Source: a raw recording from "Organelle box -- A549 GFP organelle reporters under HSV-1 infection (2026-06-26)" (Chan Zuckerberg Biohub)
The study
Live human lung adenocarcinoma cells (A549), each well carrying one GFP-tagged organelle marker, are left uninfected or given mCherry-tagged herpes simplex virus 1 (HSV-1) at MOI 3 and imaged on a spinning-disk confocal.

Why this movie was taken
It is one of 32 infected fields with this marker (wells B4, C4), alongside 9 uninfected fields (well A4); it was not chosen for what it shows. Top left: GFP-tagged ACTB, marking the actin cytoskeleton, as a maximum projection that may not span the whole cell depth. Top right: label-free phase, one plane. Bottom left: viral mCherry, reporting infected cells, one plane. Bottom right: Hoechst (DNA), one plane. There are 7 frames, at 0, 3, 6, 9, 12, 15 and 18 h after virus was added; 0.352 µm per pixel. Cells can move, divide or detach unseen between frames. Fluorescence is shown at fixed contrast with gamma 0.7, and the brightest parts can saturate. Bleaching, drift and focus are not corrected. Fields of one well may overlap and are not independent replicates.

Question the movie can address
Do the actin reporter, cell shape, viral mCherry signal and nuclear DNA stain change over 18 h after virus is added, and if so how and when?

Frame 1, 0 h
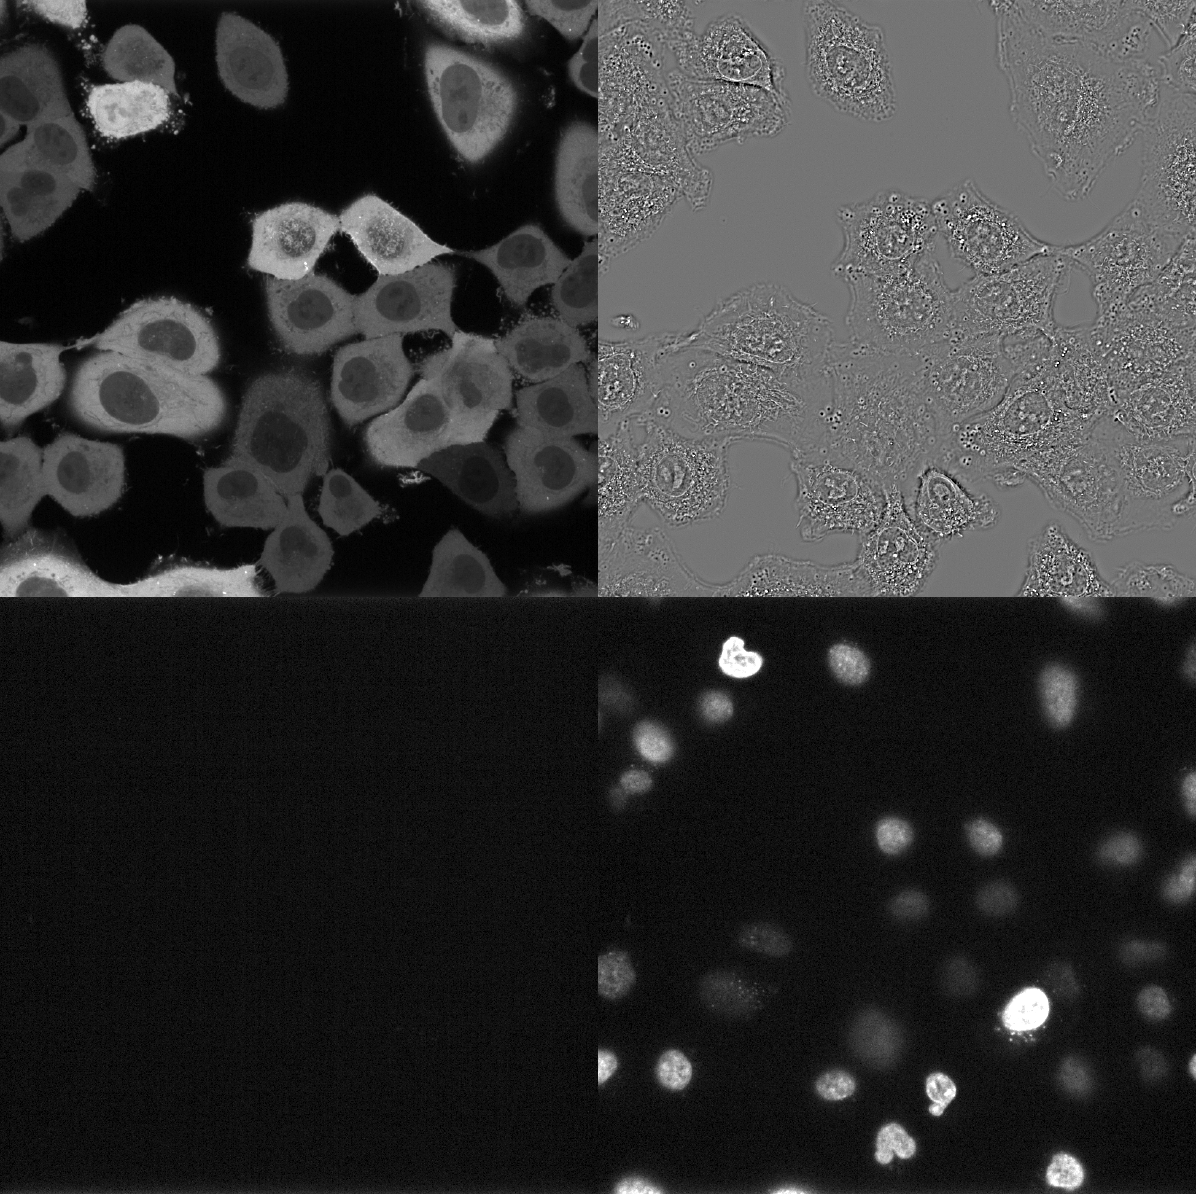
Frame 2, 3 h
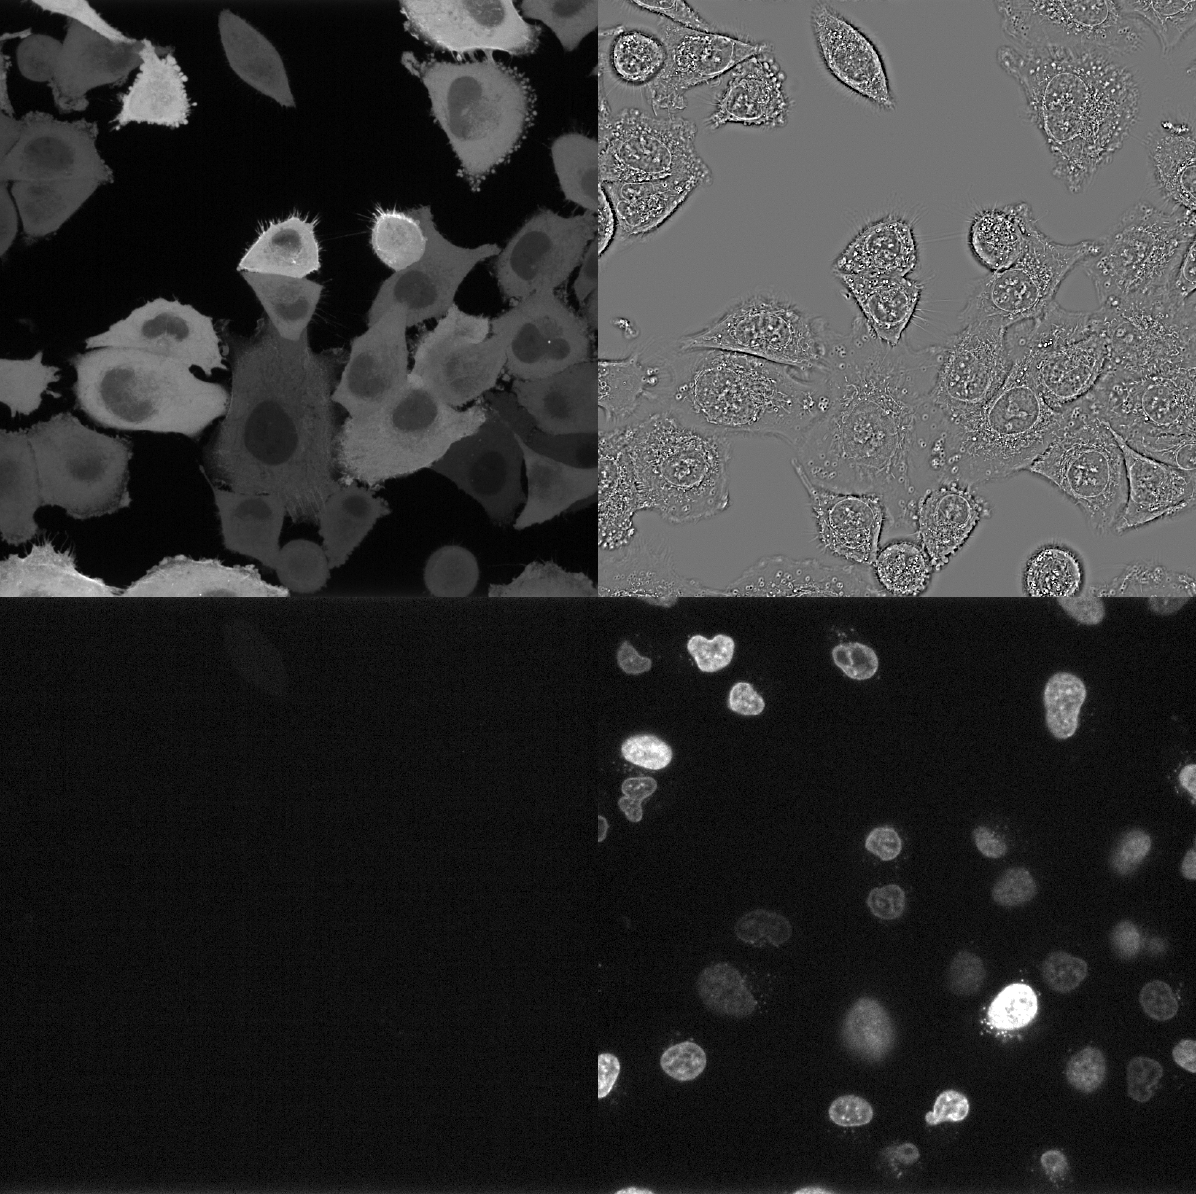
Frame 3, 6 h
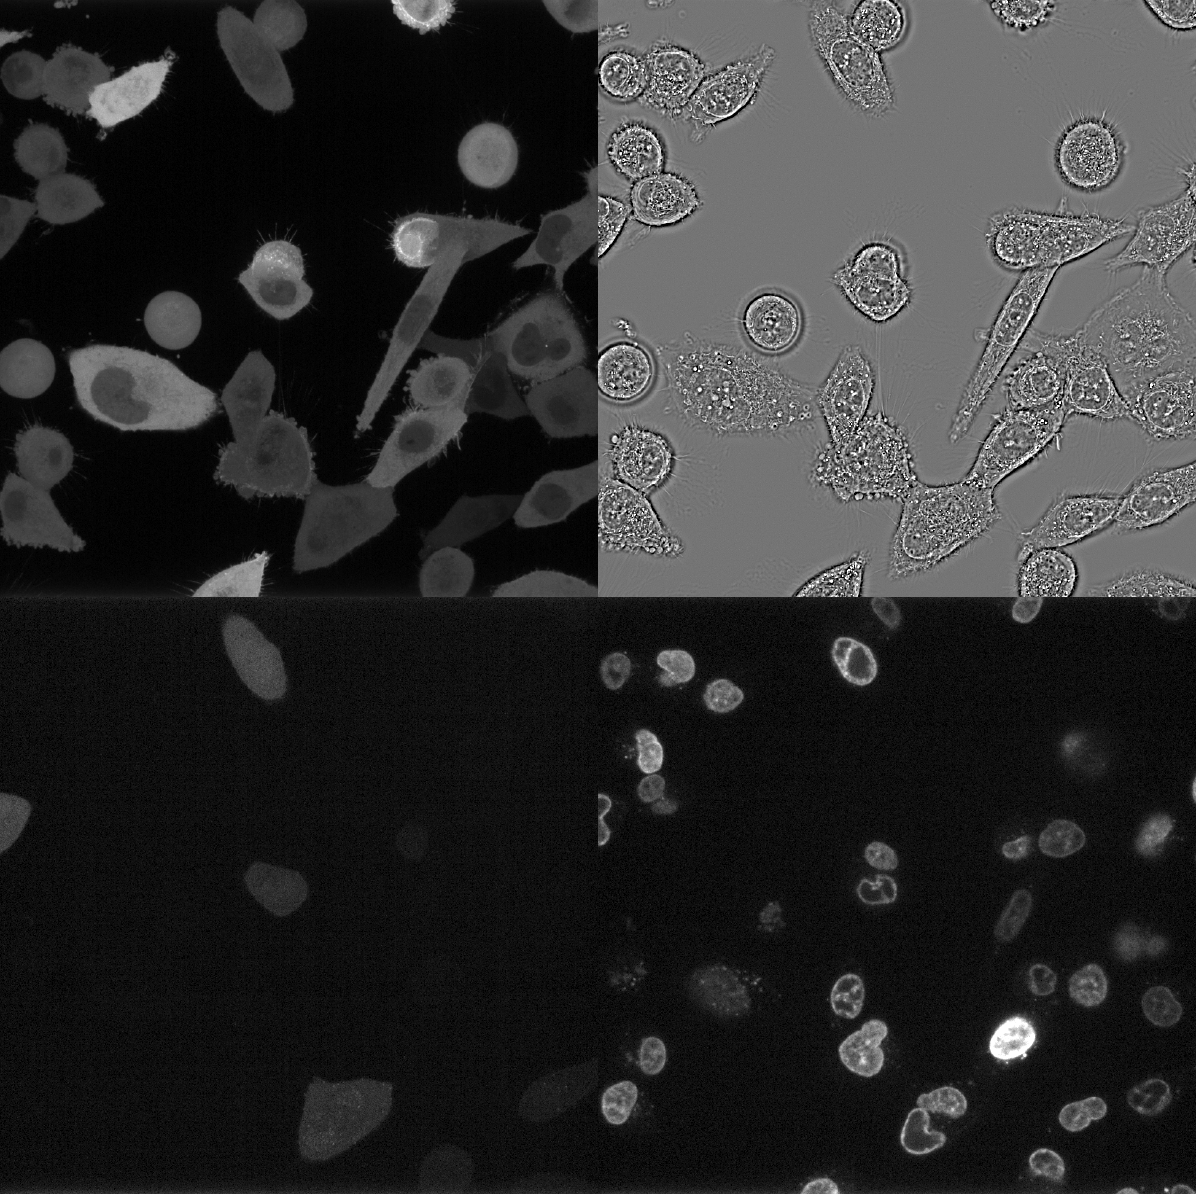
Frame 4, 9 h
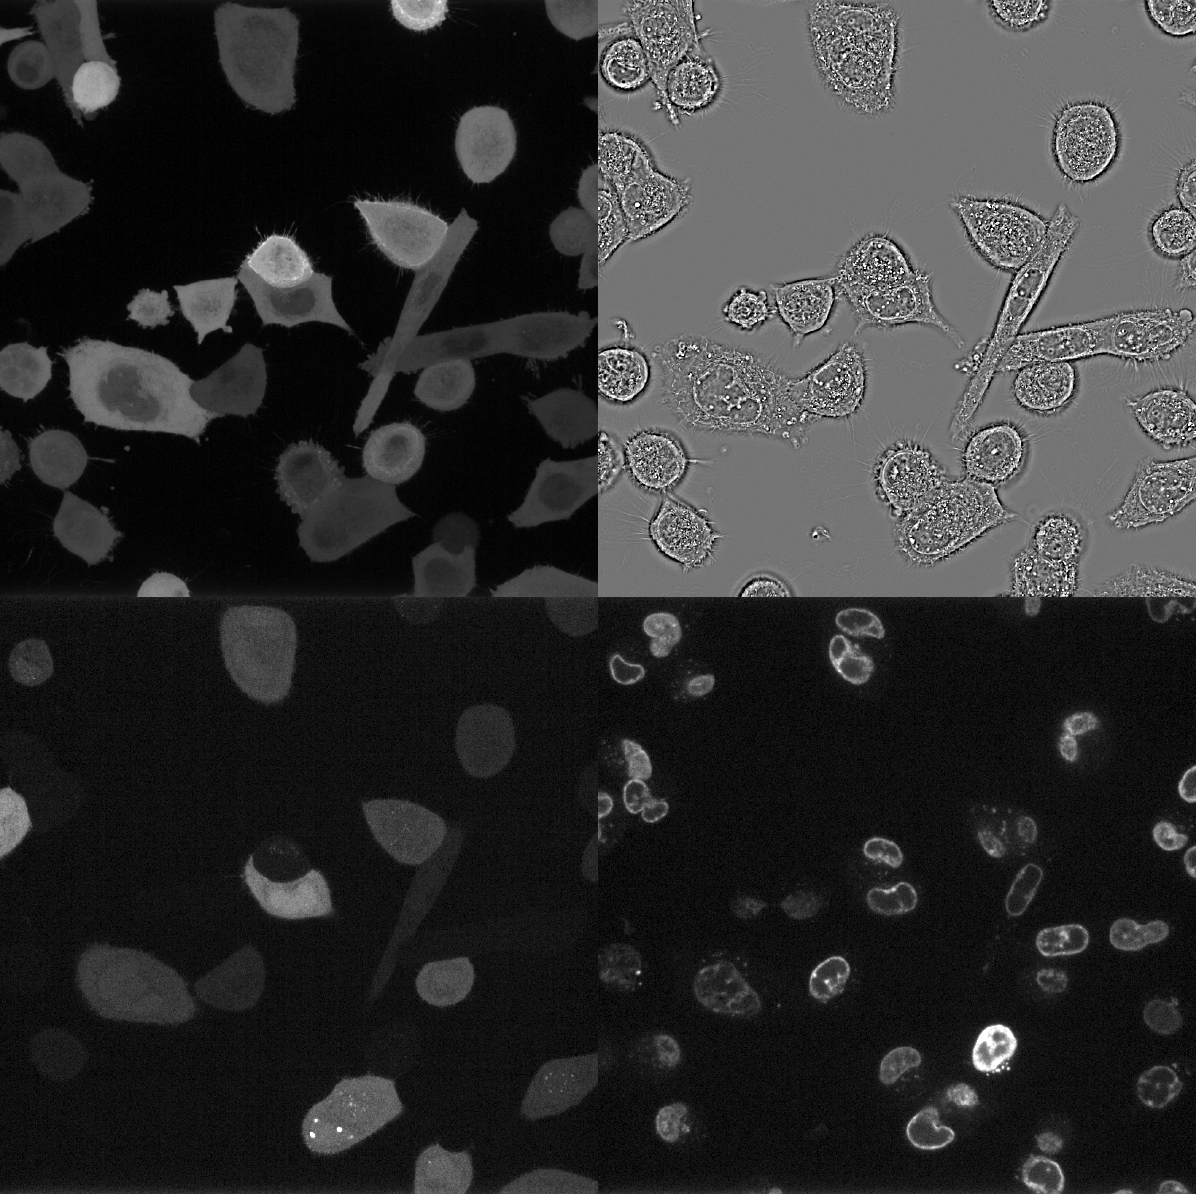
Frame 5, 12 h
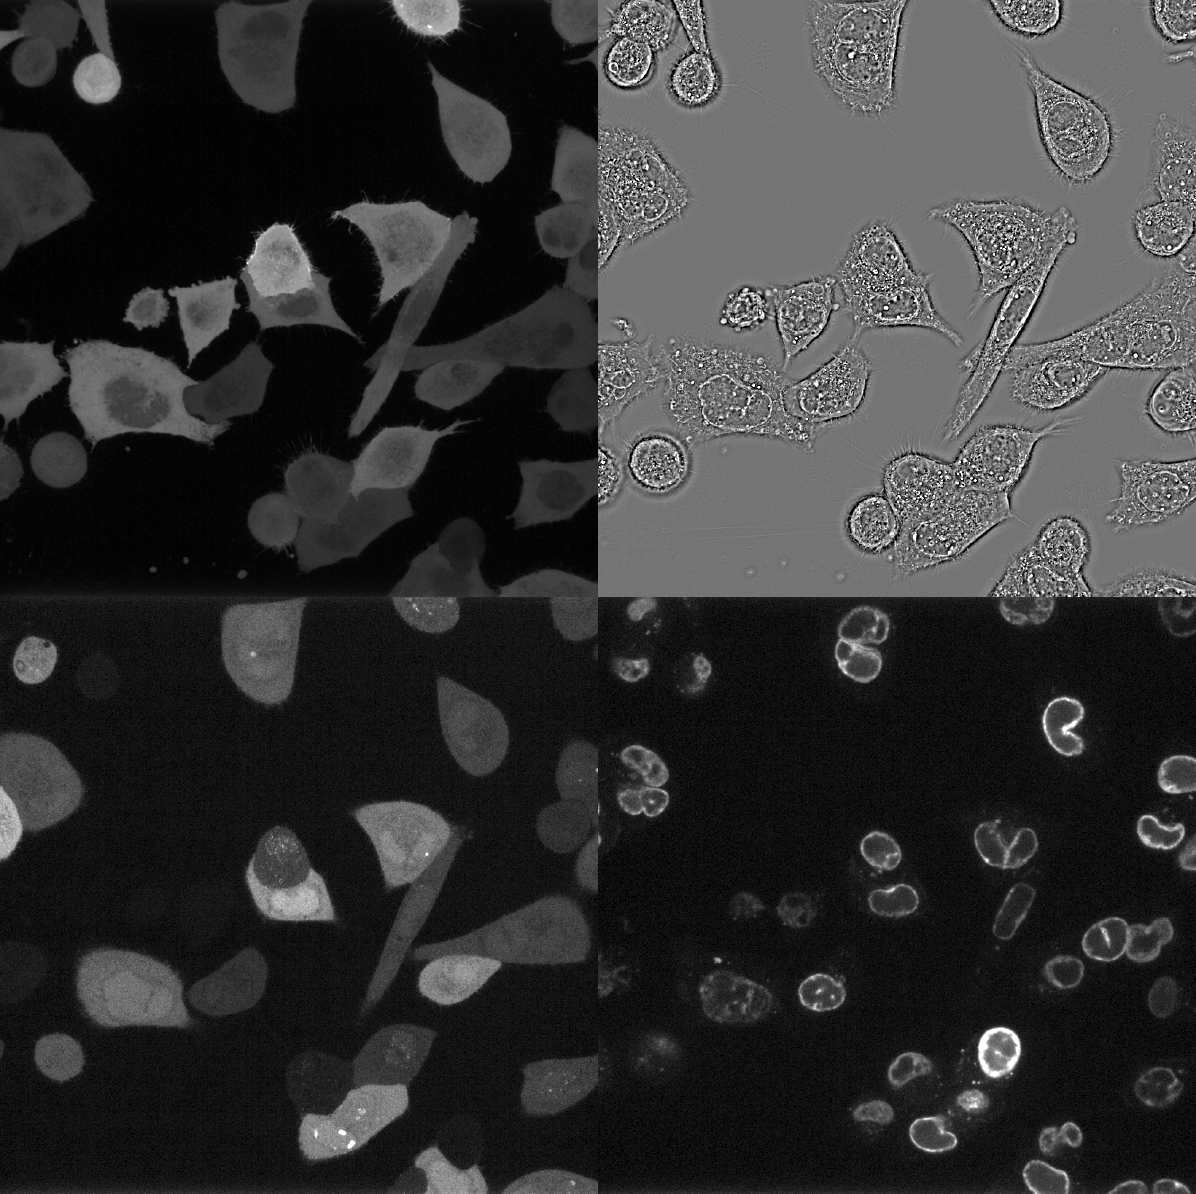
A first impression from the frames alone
Infected cell fuses with a neighbour early, with mixing of both cytoplasmic reporters. Seen: at 6 h a GFP-bright ball with faint mCherry abuts a dim, mCherry-negative cell. At 9 h one outline holds two nuclei, with even GFP between the two earlier levels, roughly conserved total GFP and uniform mCherry. Unequal GFP expression acts here as an accidental content-mixing assay. The former spindle cell, the left-edge sheet and the right-hand elongated cell look similar but are less secure. Known: HSV-1 fusion glycoproteins can join cells. Inference: fusion occurs while mCherry is still weak, so one infected cell may bring viral proteins to a partner before that partner expresses them itself. Whether this strain is syncytial is not stated.

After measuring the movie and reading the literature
Two herpes-infected cell pairs appear to fuse early
In one field of lung cells given herpes simplex virus, two of three closely followed touching pairs, each with one virus-reporter-positive and one still-negative cell at 6 hours, looked by 9 hours like a single cell with two sets of nuclei and evenly spread reporter, which fits cell fusion but does not prove it.

What is missing first: no membrane marker, fusion block or fast imaging exists here, and uninfected fusion was not scored as a rate. Merger is therefore inferred and viral cause untested.

Unequal GFP-actin and viral mCherry give an accidental content-mixing assay. At 6 h a GFP-bright ball with faint mCherry touches a dim cell with none (GFP about 515 against 142-179; mCherry 34 against background). Each has a nucleus. At 9 h there is one outline, even in GFP and single-plane mCherry, with two nuclei that stay together to 18 h. By eye, bright mCherry foci then appear in one nucleus only, which argues against a single lobed nucleus.

Several measurements do not help. GFP fell x0.77, inside the control range of x0.59-1.11. Simple mixing predicts 262; 327 was seen. Summed GFP rose to 1677 at 12 h with area, so conserved total GFP is not evidence. Lobed nuclei arise without a visible partner. mCherry rose several-fold, so even mCherry could be new synthesis.

A second pair in the field is stronger. At 6 h an mCherry-filled spindle (130) touches a round cell (8). At 9 h one outline of about their joint area has mCherry 124 throughout the positive area, CV 0.09, with two nuclear groups. Four other positive cells, matched by position, rose about 3- to 8-fold while this one stayed flat, as dilution would give. Its GFP is uninformative and it touches the frame edge.

Of seven hand-picked pairs in four infected fields, two merged, one probably did (C_4_14) and four kept a boundary. The adjacent bright/dim pair kept its steps to 18 h. A C_4_10 pair looked merged at 9 h but showed a boundary at 12 h. No fusion was noticed in two uninfected fields, a weak negative.

Could display processing create it? GFP is a maximum projection, so a bright cell can hide a dim one; mCherry and Hoechst are single planes, which argues against this but can miss structures at other depths. Gamma was undone; target GFP was unsaturated at 6-9 h. Three-hour sampling hides movement.

Fusion is the best explanation (about 70% for the target, 85% for at least one pair). The partner may be infected but lagging, so transfer of viral proteins to a naive partner is untested. The nearest paper opened, PMC12499918, reports entry-associated syncytia with HSV-1 gK variants in Vero cells; PMC5962101 reports partner preferences of gB and gK syncytial mutants and no syncytia with untreated wild type. What is left is the A549 setting, followed pairs, and one example of unlike nuclei in apparently shared cytoplasm.

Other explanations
1) Bright cell respreads and the dim cell leaves: the target's GFP fall lies within the control range, and mCherry rose anyway, so intensity does not exclude this. Against: two nuclei at 9-18 h, one seen in the bright cell at 0-6 h; approximate nuclear accounting by position leaves no dim cell unassigned, though one dark cell could be reassigned. About 20%.
2) One lobed nucleus, not two: a round cell without a visible partner from 6 h, at (475,140), shows a lobed, kidney-shaped nucleus. Against: complete rims, separation at 9 h and different mCherry by eye. About 8%, overlaps rival 1.
3) Overlay or engulfment: possible in a maximum projection. Against: mCherry and Hoechst are single planes. A C_4_10 pair looks merged at 9 h but has an mCherry boundary at 12 h, so the error is real; the target shows none through 18 h. About 5%.
4) Failed division: unlikely; unequal GFP, interphase-like nuclei.
5) Non-viral fusion: not excluded. Multinucleate cells exist in A_4_5 at 0 h.

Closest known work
Nearest: PMC12499918 (opened in passages). HSV-1 gK variants form syncytia on entry in Vero cells, even with foscarnet; the authors discuss fusion of infected with uninfected cells. Same: early HSV-1 fusion. Differs: selected mutants, Vero, counts of nuclei, not a followed pair with content mixing. It also says high MOI caused little syncytia formation on entry in all its mutants before describing the gK exception.
PMC5962101 (opened in passages): wild-type HSV-1 fuses Vero cells with salubrinal; gB-syn mutants prefer adjacent uninfected cells, gK-syn infected ones. Against easy fusion here: untreated wild-type KOS did not form syncytia (3 or more nuclei) at 18 h. Differs: drug or mutant, endpoints at 12-24 h.
Abstracts only: PMC1779275 (fusion-from-without by ANG path), PMC2453120 and PMC3131258 (fusogenic HSV-1).
Left as new: the A549 setting and following individual pairs; no such report was found, within searches limited to openly licensed titles and abstracts.

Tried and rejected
Summed GFP as conservation test: rejected, sum tracks area. GFP mean fall as proof of mixing: rejected, inside control range. Summed mCherry: rejected, new expression. Nuclear area as proof of two nuclei: rejected, the lobed nucleus at (475,140) reaches 2974 px at 15 h against 2275 for the target. C_4_10 pair: rejected, boundary at 12 h. Bright uninfected pair in A_4_1 that looked bridged at 12 h: rejected, one member rounded with a metaphase plate at 15 h.

